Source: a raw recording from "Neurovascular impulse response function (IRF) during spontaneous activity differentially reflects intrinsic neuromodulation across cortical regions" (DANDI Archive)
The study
The authors use widefield imaging of dorsal cortex in awake, head-fixed mice to ask whether the coupling between spontaneous neuronal activity and blood changes depends on neuromodulators such as norepinephrine and acetylcholine.

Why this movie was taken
It is one of many recordings of spontaneous activity, here from a series made before and after noradrenergic receptor blockers; this run is 50 to 60 min after injection. The female Thy1-jRGECO1a mouse (Thy1_301) has a cannula and a window over one hemisphere, anterior up. Left: population neuronal calcium (jRGECO1a, -11.4 to +19.1% dF/F, black to white). Right: total haemoglobin, i.e. blood volume (-2.9 to +3.1 µM). Both show change from each pixel's clip median, so brighter is more and steady differences are removed. 54 s, 181 frames, 0.3 s apart; every second haemoglobin frame is interpolated. Maps are smoothed and masked, and calcium is corrected for haemoglobin absorption; vessel artefacts may remain, and motion and bleaching were not further corrected. Single cells are not resolved; scale not recorded. No stimulus; whisking and body movement rise at about 14-16 s and, less, 38-40 s. The clip was not chosen for its content.

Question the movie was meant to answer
With noradrenergic receptors blocked, how do spontaneous calcium and blood volume vary across the cortex, and how are they related in time and place?

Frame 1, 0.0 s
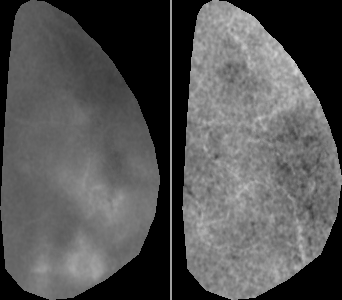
This is one dorsal cortical hemisphere of an awake mouse, its straight edge probably lying along the midline. Here jRGECO1a reports pooled calcium, hence activity, mainly in Thy1-expressing excitatory neurons and their processes, while total haemoglobin reports the blood held in pial vessels and the capillary bed beneath. In cortex generally, active neurons, interneurons and astrocytes relax arteriolar muscle, so blood volume rises about a second or more after calcium. Noradrenaline from the locus coeruleus can both change neuronal excitability and constrict vessels; with its receptors blocked, the test is whether blood volume follows local calcium differently.

At this moment the cortex is in a modest, regionally patterned state rather than a global burst. Calcium is raised in posterior, probably visual, cortex and along an oblique band into posterolateral, probably somatosensory or parietal, cortex, but sits below its median in anterolateral cortex. Blood volume does not copy this map: it is near its median over most of the cortex and low laterally and in a small frontal patch, while thin branching lines mark surface vessels. The mismatch could reflect haemodynamic delay, with blood still carrying earlier activity, so one frame cannot show uncoupling.

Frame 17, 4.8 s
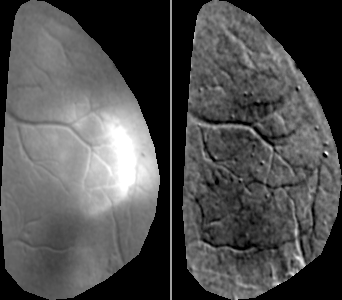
The lateral cortex, probably the whisker somatosensory field, swings from quiet to a strong synchronous burst. After modest activity at 1.2-2.4 s its jRGECO1a signal stays below median from 2.7 to 4.5 s, lifting only partly at 3.6 s, then jumps by about 20% dF/F in one 0.3 s step to the top of the range at 4.8 s. The silent and bursting zones nearly coincide, so one recurrently connected population probably disengages and then fires together, driven by its own circuitry or by thalamus. The oblique posterior band, active at first, shares the silence. No marked whisking accompanies the burst, so a spontaneous event is plausible.

Posterior cortex, probably visual, loses its raised calcium within a second, rebounds weakly near 2.4 s and is low again from 3.3 s. Blood volume there falls later and is lowest now, which fits delayed withdrawal of vasodilation, although a more widespread decline contributes. Laterally, blood has not surged with the burst: vessels need a second or more to respond, so this is not yet uncoupling. The paired bright and dark vessel edges probably reflect slight brain motion, not dilation.

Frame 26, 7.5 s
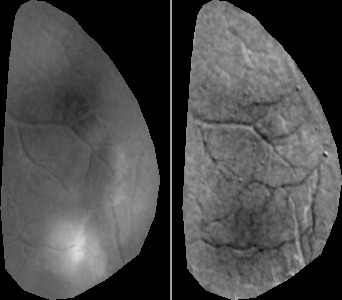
The lateral, probably whisker somatosensory, cortex fires in repeated population bursts. Its jRGECO1a signal collapses by 5.7 s, returns near maximum at 6.0 s, drops again at 6.3 s, fires again at 6.6 s and has largely faded by 7.5 s. This alternation, every second or less, resembles the up and down states of quiet or drowsy cortex, in which recurrent excitation ignites a network and then inhibition or adaptation silences it; frames 0.3 s apart would miss anything much faster. Noradrenergic blockade may favour that state, but this run alone cannot show it.

Posterior, probably visual, cortex keeps different timing: after a brief weak rise at 6.0 s it dips, deepest at 6.9 s, then bursts as lateral activity wanes. That could be propagation or separate thalamic drive.

Blood volume responds more slowly and broadly. By 7.5 s it has climbed back to about its median laterally, as expected after the bursts, but also frontally, without comparably strong calcium, suggesting a shared vascular component. Posterior blood remains low beneath the new burst, which is too recent to have drawn a response.

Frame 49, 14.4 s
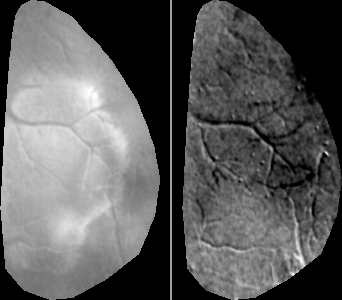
Cortex moves from alternating local bursts to a broadly active state as whisking and body movement begin. Lateral, probably whisker, cortex fires once more at 8.1 s, falls silent by 8.7 s and is deepest near 9.9 s, when an oblique posterior band is also low. A more anterior patch, probably sensorimotor, fires at 10.8-11.4 s and quietens at 12.0 s; at 12.3 s it fires again together with lateral and posterior cortex. By 14.4 s calcium is raised across most of the hemisphere, though parts of far lateral and far posterior cortex lag. Sensorimotor feedback, thalamic drive and acetylcholine could all contribute despite the noradrenergic block.

Lateral blood volume peaks at 9.0 s over cortex already silent, about 2.5-4 s after the bursts of 4.8-6.6 s, then falls to its trough near 13.2 s, about three seconds after the deepest silence. Delayed neurovascular coupling predicts both. Posterior blood has also recovered by 9.9 s, about two seconds after that region's burst. The lateral decline spreads over the anterior patch despite its 10.8 s burst; a shared component may contribute, or the response may simply not have peaked, since blood there turns upward after 13.2 s. The new broad activation is too recent to judge, and brain motion probably sharpens the vessel edges.

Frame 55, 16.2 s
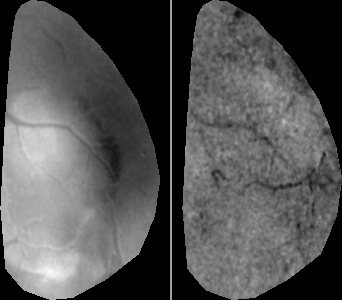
Movement-related activity concentrates medially and posteriorly while lateral cortex drops out. The anterolateral strip active at 14.4 s fades by 15.0 s, while a medial patch, probably hindlimb and trunk sensorimotor cortex, peaks at 15.0-15.3 s and declines from 15.6 s. Since the mouse is moving, the patch probably combines motor drive with sensory feedback from limbs and trunk. Far posterior, probably visual, cortex rises with it at 14.7-15.0 s and stays high to 16.2 s, so the two may share a movement-related input. Lateral and frontal calcium falls meanwhile, and the strip drops steeply between 15.9 and 16.2 s, suggesting inhibition or lost recurrent drive.

Blood volume climbs out of its deficit over anterolateral cortex, becoming the highest on the map by 16.2 s, though only about its median, just as its neurons quieten. Because the climb began near 13.8 s, it probably answers the lateral bursts of 12.3-12.9 s as well as the 14.4 s activity, so coupling there persists despite the block. Medial blood has only started to rise, but its burst is barely a second old. Vessel edges that reverse polarity around 15.3-15.9 s probably reflect brain motion, not dilation.

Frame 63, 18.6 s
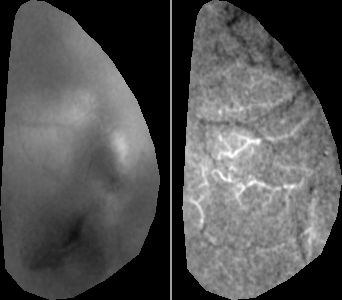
The pial arterial network is now dilating, probably as a delayed response to the movement-related activity. From 16.5-17.1 s haemoglobin rises in fine branches over the still-active medial patch, about 1.5-2 s after its 15.0-15.3 s burst. By 18.3 s the longer, laterally directed trunk behind it has gone from below to above its median. This steady gain, without paired edges, fits real dilation better than brain motion. Medial branches lead the lateral end of the trunk by roughly 0.7 s, so the signal probably travels upstream along endothelium and muscle, as in conducted vasodilation elsewhere (PMC12337775), although staggered local drive is possible. Despite the noradrenergic block, this response persists. Frontal blood stays low even though frontal calcium rose at 14.4 s, so coupling there looks weaker.

Neuronal activity meanwhile reorganises faster. The lateral, probably whisker, strip stays silent until 17.7 s, then its anterior end bursts by 18.3 s and the silence behind it lifts by 18.6 s, suggesting a spreading up state. Posterior, probably visual, cortex quietens by 17.1 s, fires briefly at 17.7 s and is deeply silent by 18.6 s, while its blood remains near median.

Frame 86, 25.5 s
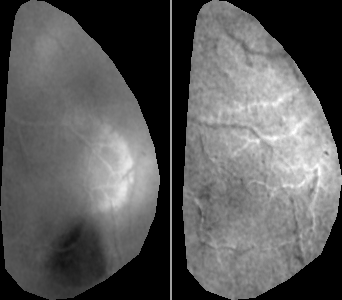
The cortex returns to rapid regional bursting now that the marked movement has passed. Lateral, probably whisker, cortex spreads its small burst into a near-maximal one by 19.8 s and fires again at 20.4-20.7, 21.3-21.6, 22.2, 23.7, 24.9 and 25.5 s, with brief collapses between. Its recurrent network probably fires, silences itself through inhibition or adaptation, and recovers. Posterior, probably visual, cortex is often out of step: low at 19.8 and 22.2 s, active at 21.0 s as anterior sensorimotor calcium drops and at 21.9 s in a lateral gap, and deeply silent at 25.5 s. At 24.3 s the anteromedial patch fires while the far lateral edge is low.

Blood volume shifts from medial to lateral cortex. Medial branches and tissue peak near 21.0 s, about six seconds after the movement burst, and fade by 25.5 s. Lateral tissue fills from about 22 s and its arterial segments follow. Vessels probably sum the repeated lateral bursts, so local coupling persists under the block, and local drive adds to any upstream conduction. Frontal blood also rises, suggesting a broader component. Paired edges at 19.8-22.2 s come and go without body movement, so slow brain motion, perhaps from breathing, is likely.

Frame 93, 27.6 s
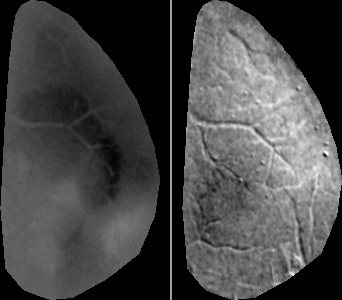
The lateral, probably whisker, network recruits its neighbours and then shuts down along much the same arc. Its burst spreads anteromedially into probable sensorimotor cortex by 25.8 s, consistent with horizontal excitation or shared thalamic drive. Most of the arc's jRGECO1a signal collapses by 26.1 s, leaving a posterolateral remnant. Calcium dips again at 27.0 s, partly recovers at 27.3 s and is low along the whole arc by 27.6 s, so the silence probably reflects renewed network disengagement rather than one long refractory period. Posterior, probably visual, cortex leaves its silence at 25.8 s, dips again and fires briefly at 27.3 s.

Anterolateral blood volume peaks near 25.8 s and stays raised while neurons below fall silent, as a slow vascular response to the bursts of the previous several seconds would do. Posteromedial blood continues a decline that began near 22 s, dropping about 1 µM below its median by 27.6 s. Calcium there has stayed near median since the movement burst, so this looks like the end of that hyperaemia, overshooting into an undershoot, rather than a response to a new silence. Brain motion probably sharpens vessel edges at 27.6 s, obscuring arterial calibre.

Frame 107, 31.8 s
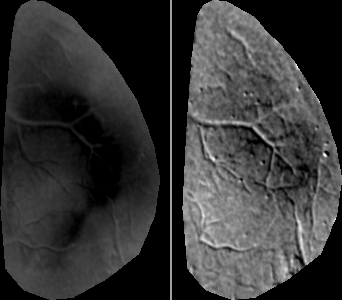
Lateral, probably whisker, cortex slides from weak rebounds into sustained disengagement, and its vessels give up their extra blood. jRGECO1a recovers only briefly at 27.9 and 28.5 s, then stays below median from 29.1 s, deepening by 29.7 s as an oblique posterior strip joins it. Posterior, probably visual, cortex fires at 27.9 and 28.8 s before it too falls quiet. Frontolateral cortex partly escapes, with calcium rising by 30.3-31.2 s, but by 31.8 s silence covers the arc, probable sensorimotor cortex and most of the hemisphere. Shared loss of thalamic or recurrent drive is plausible.

Blood volume nearly reverses its map. The lateral excess, shrinking since firing weakened at 26.1 s, levels by 29.7 s and becomes a clear deficit by 31.2 s, about two seconds into the sustained silence. Darkening of tissue and fine branches suggests arteriolar tone returning, so local coupling persists under the block. Posteromedial blood instead climbs back from its undershoot to slightly above median while calcium there is flat or falling, so local activity does not explain it; a slow vascular rebound or shared inflow could.

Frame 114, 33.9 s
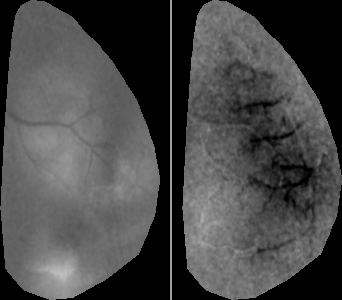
The lateral arterial tree is now constricting, probably because weakened firing and then the sustained silence from 29.1 to 31.8 s withdrew its dilator drive. Haemoglobin falls along discrete branches entering from the lateral side, as middle cerebral branches do, and from 32.1 s they darken, joined by a posterior segment by 33.9 s beside the long-silent oblique strip. Continuous narrow darkening without paired edges fits smaller calibre better than motion. The trunk reaching the midline does not take part, so it is probably a vein. If the block is effective, returning intrinsic muscle tone or another constrictor, rather than noradrenaline, could close these arteries.

Neurons have already restarted. Lateral cortex fires at 32.1 s, drops by 32.4 s and partly revives; sensorimotor cortex is silent again at 33.0-33.3 s, then recovers as medial parietal cortex activates. Far posterior, probably visual, cortex bursts at 33.9 s. Lateral blood bottoms at 32.4-33.0 s, about three seconds into the silence, and is still low at 33.9 s. The 32.1 s burst may be too recent, or too brief to offset the preceding silence.

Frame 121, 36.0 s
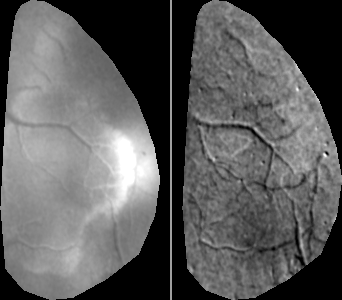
Lateral, probably whisker, cortex resumes rapid alternation, and its blood deficit begins to lift. Lateral neurons fire at 34.5 s while posterior, probably visual, cortex and its oblique strip fall silent. By 34.8 s activity covers much of the hemisphere, including medial and sensorimotor cortex, and at 35.1 s it is strongest in the oblique strip and visual cortex, suggesting horizontal excitation or staggered thalamic drive. The lateral arc is deeply silent at 35.7 s as a medial sensorimotor patch fires, then reaches the top of the range at 36.0 s, now with the oblique strip joining. Lateral and oblique populations therefore switch between opposed and shared activity, which argues against fixed mutual inhibition.

Lateral blood volume creeps up from its trough, perhaps answering the 32.1 s firing, then rises faster to about its median by 35.4-36.0 s. This fits dilation starting about a second after the 34.5 s burst; the newest burst is too recent to contribute. Posterior tissue darkens around the oblique strip, plausibly a delayed result of the long posterior silence from about 29.4 to 33 s rather than the brief dip at 34.5 s. Brain motion probably produces the new paired vessel edges, so arterial calibre is uncertain.

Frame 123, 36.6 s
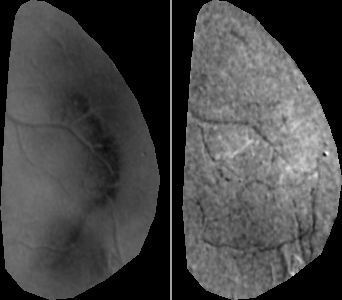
Lateral, probably whisker, cortex and the oblique posterior strip shut down together, much as they fired together. Their jRGECO1a signal begins collapsing in the strip and posterior arc by 36.3 s, leaving only a lateral remnant, and by 36.6 s much the same arc is deeply silent, now reaching forward into sensorimotor cortex. As the indicator itself takes time to decay, spiking probably stopped almost at once after the peak, through recruited inhibition, adaptation or lost thalamic drive. Calcium also falls across most of the hemisphere, least in medial parietal cortex, so a shared withdrawal of drive accompanies the local one.

Lateral blood volume moves the other way, rising above its median as the neurons quieten. About two seconds after the 34.5 s burst, this fits a delayed response, with the 36.0 s burst perhaps just starting to add. Fine medial branches also fill, consistent with the 34.8 s medial activity. Posterior tissue stays low. The paired vessel edges have largely gone, making real dilation more credible.

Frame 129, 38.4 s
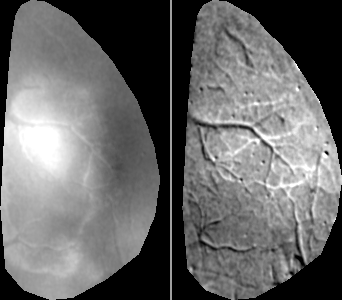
Medial cortex, probably hindlimb and trunk sensorimotor, takes over as the second, smaller movement begins. Its jRGECO1a signal rises at 38.1 s and reaches the top of the range by 38.4 s, in much the same place as at 15.0-15.3 s, so motor drive and limb feedback probably recruit this population repeatedly. Before that, a lateral burst at 36.9 s fades as weaker activity persists frontolaterally until 37.5 s, and silence reoccupies the arc by 37.8 s. Lateral cortex stays relatively quiet during the medial burst, while posterior cortex emerges from silence.

The arterial tree that constricted around 33.9 s now dilates. Lateral and medial parietal branches brighten steadily to 37.8 s without strong paired edges, as a summed, delayed response to the lateral bursts of 34.5-36.0 s would do. Medial branches fill before the new medial burst, so they probably reflect activity at 34.8-35.7 s or conducted dilation. The midline-reaching trunk does not brighten, supporting a vein. Motion sharpens the edges at 38.4 s.

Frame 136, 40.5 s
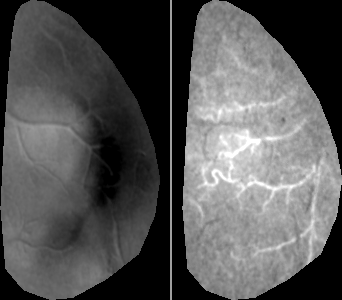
The medial, probably hindlimb and trunk sensorimotor, cortex ends its burst while its blood supply keeps filling. Its jRGECO1a signal stays near maximum to 39.0 s, spreads forward as it weakens, and decays to a low residue by 40.5 s. Far posterior, probably visual, cortex bursts at 38.7-39.0 s, perhaps through shared movement-related drive. Lateral, probably whisker, cortex instead sinks into deep silence from 39.6 s, joined by an oblique posterior patch.

The fine medial arterial branches and surrounding tissue brighten further from 39.0 s and are brightest at 40.5 s, about two seconds after the medial peak. The response is not a clean repeat of the one after 15 s, because these branches had already begun to fill before the movement; earlier activity therefore contributes, and the burst adds to it. Local coupling under the block remains the simplest reading. Their lateral feeders stay engorged across silent cortex, consistent with upstream conduction, though the lateral bursts to 37.2 s may still be acting. Posterior blood recovers too, after bursts at 35.1 and 38.7-39.0 s, so local drive and a shared vascular component could both contribute. Paired edges have largely faded, making dilation credible; the probable vein still does not brighten.

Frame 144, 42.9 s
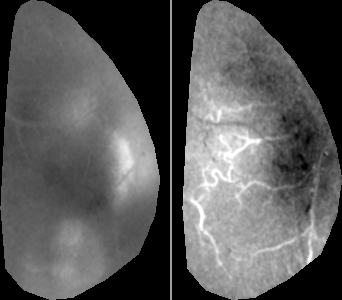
Lateral, probably whisker, cortex ends a silence of about three seconds with a strong, sharply bounded burst, while its blood supply still reflects the silence. Nearby populations fire first: anterior sensorimotor cortex at 41.4 s, a parietal patch behind and medial to the arc at 42.0 s, the posterior arc and medial cortex briefly at 42.3 s, and medial cortex again at 42.6 s. The arc falls back once before it ignites at 42.9 s as medial calcium falls. These scattered bursts look less like one travelling wave than separate networks regaining excitability, perhaps with thalamic drive.

Lateral blood volume has been falling since about 39.6 s; it passes its median near 41.4 s and is deeply low beneath the new burst. The end of lateral bursting at 37.2 s, followed by the silence, explains this with the usual delay, though a frontal decline suggests a broader component. Medial branches stay engorged while their lateral feeders fade, so upstream conduction, suggested earlier, does not hold feeders open once lateral drive is lost. A posteromedial artery also fills progressively backward from 41.4 s, probably by conducted dilation or a delayed response to the 38.7-39.0 s posterior burst.

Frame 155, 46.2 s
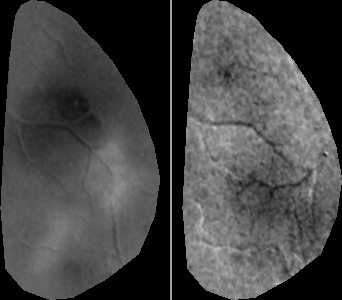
Lateral, probably whisker, cortex returns to rapid bursting, and its blood deficit, deepest at 43.8 s, starts to lift. After fading by 43.5 s and falling silent at 43.8 s, the arc fires again at 44.1 s, drops at 44.4 s and reaches near maximum at 45.0 s within a broader rise. Posterior, probably visual, cortex fires separately at 43.2-43.5 s. Modest, interrupted activity then persists laterally while an anterior sensorimotor patch falls silent at 45.6 s and its silence spreads medially by 46.2 s. Locally recruited inhibition or lost drive could explain this better than a hemisphere-wide shutdown.

Anterolateral blood volume climbs to about its median at 45.0-46.2 s, some 2-3 s after the 42.9 s burst, so delayed local coupling still operates under the block. Parietal cortex behind the arc instead stays low, and its arterial branch goes from engorged to depleted, plausibly a delayed effect of the silence in the arc and oblique strip from about 40 to 42 s. Medial and posteromedial arteries lose their excess despite only modest calcium changes, suggesting passive relaxation toward resting tone or a shared constriction. Brain motion sharpens vessel edges at 44.1-45.6 s, so the midline trunk's darkening is uncertain.

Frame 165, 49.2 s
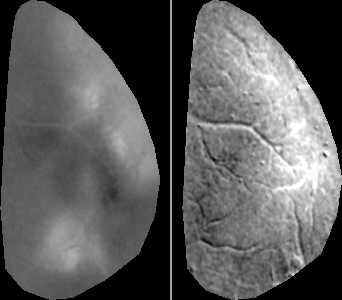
The lateral arterial tree is now dilating strongly, most likely because whisker cortex has fired repeatedly. Lateral jRGECO1a nears maximum at 46.8 s, collapses by 47.4 s and rises again at 48.6 s. Lateral blood, already climbing, passes its median near 46.5 s and fills fine lateral branches by 48.6 s; that frame has almost no paired edges, so dilation is credible. The early part of the climb must answer the bursts of 42.9-45.0 s, with the 46.8 s burst adding later. The latest burst probably came too late to contribute much.

The parietal artery depleted at 46.2 s recovers first at its lateral end, while its medial twigs stay dark through 48.3 s; by 49.2 s its lateral half is engorged. Dilation therefore starts beside the bursting neurons and extends medially, perhaps along the vessel wall, so conduction need not run only upstream.

Posterior, probably visual, cortex bursts at 47.7 and 49.2 s, when the posterior arc is quiet. Its blood is low at 48.6 s and only starting to recover, which is expected so soon after the bursts and says little about how strong coupling is there.

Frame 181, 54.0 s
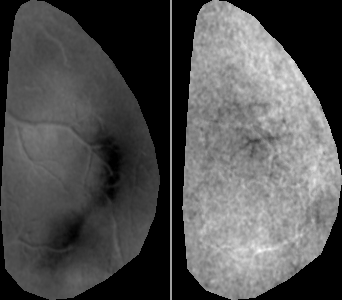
The arterial response moves from lateral to posterior cortex, probably because posterior, probably visual, neurons have burst repeatedly. Their jRGECO1a signal peaks again at 50.7 and 52.5 s, with dips at 50.1 and 51.9 s. Posterior tissue rises above its median by about 50.4 s and a transverse posterior artery stands out from 51.6 s; both stay raised to 54.0 s. These vessels probably summed several bursts, although a broader inflow may contribute. Lateral blood, highest at 49.8 s, about three seconds after the 46.8 s burst, declines after it, and further lateral firing at 51.3 and 52.2-52.8 s has not yet reversed the fall.

The parietal artery's dilation extends into its medial twigs by 50.4-51.6 s, persists there at 52.5 s as its lateral tissue fades, and has largely gone by 54.0 s. Medial calcium has been low since about 46 s; fine medial branches darken most clearly by 52.5 s, consistent with constriction after lost local drive. Opposite vascular responses in neighbouring territories fit local coupling under the block. The lateral arc and oblique strip end deeply silent together, while posterior blood remains raised, still reflecting earlier activity.

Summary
Thy1-expressing cortical neurons fire in regional population bursts, and arterioles adjust the local blood supply more slowly. Under noradrenergic block, lateral, probably whisker, cortex alternated between bursts and sharply bounded silences, often within a second (4.8-7.5, 19.8-25.8, 34.5-36.6 s), but sometimes stayed silent for several seconds (8.4-12.0, 29.1-31.8, 39.0-42.0 s). Recurrent excitation, inhibition and thalamic drive probably shape this rhythm; frames 0.3 s apart could disguise a faster one. Posterior, probably visual, cortex often kept separate timing. During both movements a medial, probably hindlimb and trunk, population fired strongly (15.0-15.3, 38.4-39.0 s) together with far posterior cortex while lateral activity waned.

Blood volume usually began to rise one to two seconds after bursts but peaked later, and it fell after sustained silences. Medial arteries began filling at 16.5 s and medial blood peaked near 21 s, six seconds after the first movement burst. Lateral arteries lost blood after the long silence (33.9 s) and refilled with renewed firing (36.6-37.8, 48.6 s), and posterior tissue and its artery filled after repeated visual bursts (50.4-54.0 s). Vessels therefore behaved like slow, local integrators of activity, with a broader vascular component superimposed.

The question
The movie answers the question partly. Both signals vary regionally, and local blood volume follows local calcium best after about 3-4 s. With the hemisphere-wide average removed, the median correlation is about 0.4, against at most 0.2 when the two signals are mismatched in time. Examples are the medial burst at 15.0 s with filling to 21 s, and the lateral silence of 29.1-31.8 s with the blood trough at 32.4-33.0 s.

This is slow. In head-fixed mice in another laboratory, blood volume lagged spiking by 1.2-1.5 s awake or asleep (PMC7758068). In a clip from this mouse before injection, the local delay was 1.2 s and the swings in both signals about half as large. Another blocked clip of this mouse gave 2.7 s, and two from a second mouse 1.8 and 2.4 s. Coupling is thus present and probably slower or longer-lasting under block, but the baseline mouse was moving far more with a wider pupil, so noradrenaline's own contribution cannot be separated from arousal.

The match is imperfect: frontal blood stayed low after activity at 14.4 s, and posteromedial blood undershot near 28 s and then recovered while calcium stayed near or below its median.

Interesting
Whisker cortex and the oblique posterior strip repeatedly fell silent together with similar borders (36.6, 40.5, 54.0 s), yet opposed each other at 34.5 s. A shared thalamic or corticocortical input, gated by state, could explain this. I am confident of the pattern, not the cause. Simultaneous thalamic recordings, EEG and area mapping would test it.

Arterial blood changes extended beyond active tissue: medial branches led the parietal trunk at 16.5-18.3 s, while dilation spread medially along the same artery over about 1.5 s at 48-49.5 s. Conducted dilation in both directions is plausible, since arterial endothelium can carry it over long distances (PMC12337775), but staggered local drive remains possible. I am moderately sure of the spread. Faster two-photon diameter imaging during focal stimulation, with endothelial signalling disrupted, would separate these.

Lateral silence accompanied or followed medial bursting in both movements (16.2, 39.6-40.5 s), and again after a medial burst in another blocked clip of this mouse. Movement-related drive may suppress part of sensory cortex, but three events are few, so confidence is modest. Many movement-aligned trials with interneuron recordings or silencing would test it.

